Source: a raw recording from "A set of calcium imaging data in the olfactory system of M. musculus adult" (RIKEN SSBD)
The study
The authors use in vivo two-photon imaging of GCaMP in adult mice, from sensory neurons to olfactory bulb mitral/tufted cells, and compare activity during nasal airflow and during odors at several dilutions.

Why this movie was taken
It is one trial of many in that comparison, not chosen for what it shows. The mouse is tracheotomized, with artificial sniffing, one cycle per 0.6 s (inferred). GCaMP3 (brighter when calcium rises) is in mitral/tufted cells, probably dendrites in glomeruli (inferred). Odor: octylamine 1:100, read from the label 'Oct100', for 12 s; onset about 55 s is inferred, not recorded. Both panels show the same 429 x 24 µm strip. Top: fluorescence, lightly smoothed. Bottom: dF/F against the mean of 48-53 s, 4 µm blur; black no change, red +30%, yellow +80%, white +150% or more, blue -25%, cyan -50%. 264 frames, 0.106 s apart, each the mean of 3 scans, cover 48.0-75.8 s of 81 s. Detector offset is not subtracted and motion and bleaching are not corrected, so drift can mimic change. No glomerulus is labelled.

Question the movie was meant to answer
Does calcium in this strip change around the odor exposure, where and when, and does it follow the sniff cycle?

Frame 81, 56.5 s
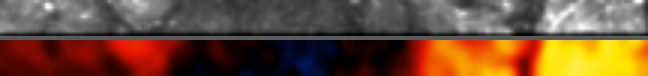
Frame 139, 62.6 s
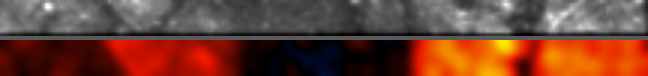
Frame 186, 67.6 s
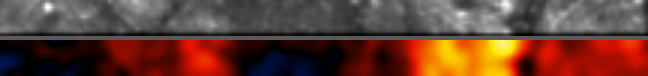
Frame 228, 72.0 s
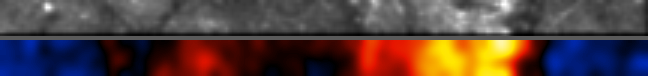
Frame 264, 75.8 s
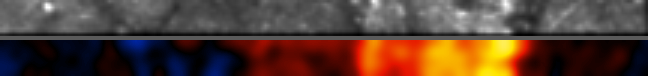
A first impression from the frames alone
Mitral/tufted calcium re-ignites after odor and changes from sniff-paced to tonic. Seen: the territory is paced at 0.60 s through the inferred exposure and dips to about 36% near 68.5 s. From about 69.7 s it climbs again to 70-75%, and it still holds 54-66% at 75.8 s. The notes put its sniff swing at about 11% during odor and 2% afterward at similar brightness. The kymograph shows the regular stripes fading after about 70 s. Established: GCaMP3 decays in a fraction of a second, so a rise and hold of this length needs continuing calcium entry or release. Inference: the dip followed by a delayed rise looks like a second state rather than a slow tail. It could be a self-sustaining tuft (glutamate spillover, external tufted or persistent currents), tonic sensory input, or loss of inhibition once the far right falls silent. Odor left in the mucus should still be gated by inhalation, unless receptors stay saturated.

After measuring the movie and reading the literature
Glomerulus stays lit after odor, loses sniff rhythm
In 4 of 4 repeat trials in one mouse, after an amine odor should have ended, one patch of output-neuron dendrites in the olfactory bulb stays about as active as during the odor and then brightens, yet for roughly two to four seconds it shows no detectable trace of the artificial sniffs that still pace its neighbors, before a weak rhythm returns about half a cycle shifted; the cause is untested.

Untested first: no odor trace, sensory-axon signal, blank or sniff-stop trial is available, so everything about cause below is inference, and all four trials show one territory in one field.

That territory (F, about 63 µm wide) lights up with octylamine and follows the artificial sniff, swinging about 30 points every 0.60 s around a mean near 65-70% in the main movie. At about 67-68 s, the inferred odor end, neighbors change together: the far right falls below baseline, patch C fires an off-burst, and E, nearly silent until then, begins to climb. F stays lit, then rises in 4/4 trials from 65-74% late in the odor to 87-103% after 72 s. Meanwhile its sniff rhythm disappears. At 69.5-71.9 s the fitted swing is 2-3 points in 4/4 trials, no more than at control frequencies, although A, C, D and E in the same frames swing 10-14 points. Odor-period cycles of the same brightness swung 30-38 points, against 8-11 afterward including noise, so indicator saturation is not the reason there. Sixteen blocks inside F show no hidden opposite phases above a noise of 4-6 points. The pattern within F is unchanged (r 0.95), and shifts are a fraction of a micrometer. Frame averaging and the excerpt apply equally to the paced neighbors.

Results against the first reading: a clear dip exists in 1/4 trials, so 're-ignites' is too strong, and 'tonic' is brief. Low-swing time totals 2.1-3.6 s. A rhythm of about 9 points then returns, half a cycle shifted relative to D (-0.10 to +0.41 cycle), in 4/4 trials. The rhythmless interval might therefore be a crossover between two opposite rhythms.

GCaMP3 decays in well under a second (general knowledge), so continuing calcium entry or release is needed. I favor octylamine lingering at a sensitive receptor, about 45%. Against it: the far right shows no lingering drive, C reverses phase while odor is still on, and clearance alone predicts decline, not a rise. Release from inhibition, about 30%, is a strong rival: D is less paced during odor and recovers, and E rises only afterward. A self-sustaining tuft has no specific support. Sensory-axon imaging with an odor trace, or stopping the sniff after odor, would separate these.

The nearest opened paper, PMC13066794, reports lasting, inverted post-odor activity in mitral/tufted dendrites, with odor-excited glomeruli suppressed; F is an exception. What remains new, in what I could read, is loss and shifted return of sniff pacing at maintained brightness. The source paper was unavailable and Patterson 2013 was not open.

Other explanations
1. Release from lateral inhibition / bulbar afterimage, about 30%. For: D's swing halves during odor and recovers; E, nearly silent through the odor, ramps up within 2-4 s of its end; PMC13066794 proposes release of inhibition for post-odor activity. Against: in that paper odor-excited glomeruli are suppressed afterward, and F is the opposite; release alone does not remove pacing.
2. Self-sustained glomerular tuft (glutamate spillover, external tufted or persistent currents), about 10%. For: high signal without pacing, same pattern. Against: it rises for seconds rather than decaying, sniff pacing comes back, and independence from input is untested.
3. Sensory axons recovering from depolarization block as concentration falls, about 10%. For: off-burst in C at 67 s, later ramps in E and F. Against: F was strongly paced through the odor.
4. GCaMP3 saturation hiding the rhythm: <5% for 69.5-71.9 s (brightness-matched cycles). After 72 s it may shrink the swing, because the mean (87-103) approaches the odor-period maximum (101-115).
5. Opposite phases cancelling inside F: not seen in 16 blocks per trial, but block noise (4-6 points) hides anything smaller.
6. Motion, focus, neuropil leak, bleaching, display: do not fit checks.

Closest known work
Nearest opened: PMC13066794, M/T glomerular dendrite calcium in mice; activity persists seconds to a minute after odor, with OFF patterns anticorrelated with ON. Same: post-odor M/T glomerular activity; C and E behave like its OFF units. Differs, and left as new: an ON glomerulus that stays on, and the loss and half-cycle-shifted return of sniff pacing at maintained brightness (not treated in the passages I read).
PMC3761593, Patterson 2013, 'persist as an odor afterimage' (tried, not open): the most likely place for a similar result.
PMC3578271 (opened): OFF calcium responses in juxtaglomerular cells; no loss of pacing in the passages.
PMC7378796 (opened): mitral and tufted cells lock to the sniff at different phases; no post-odor switch in the passages.
PMC6397952 (opened): M/T cells signalling concentration decrements sniff by sniff; different time scale.
PMC4585128 (opened): 30 s odor depresses later glomerular responses; opposite direction.
PMC4672005 (opened): cites afterimages; none measured in the passages.
PMC5890244, PMC8127944, PMC5719977, PMC3432043 (opened): nothing matching in the words searched.

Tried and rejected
Focus drift (pattern correlation, block registration), pixel clipping, spillover from G, indicator saturation (brightness-matched cycles), end of artificial sniffing (A, C, D, E, G still paced), noise (control frequencies), opposite phases inside F and frequency doubling: none explains it. Averaging of 3 scans to 0.106 s leaves 5.7 frames per sniff and applies equally to D and to F during odor, so it cannot remove a 0.6 s rhythm from F alone. The excerpt ends at 75.8 s, so the end of the plateau is not seen. 'Re-ignition from a dip' rejected as a general feature (1/4). Not possible: dilution, blank and sniff-stop tests. The printouts of checks were cut at the end; nothing from missing lines is used. A first script failed.

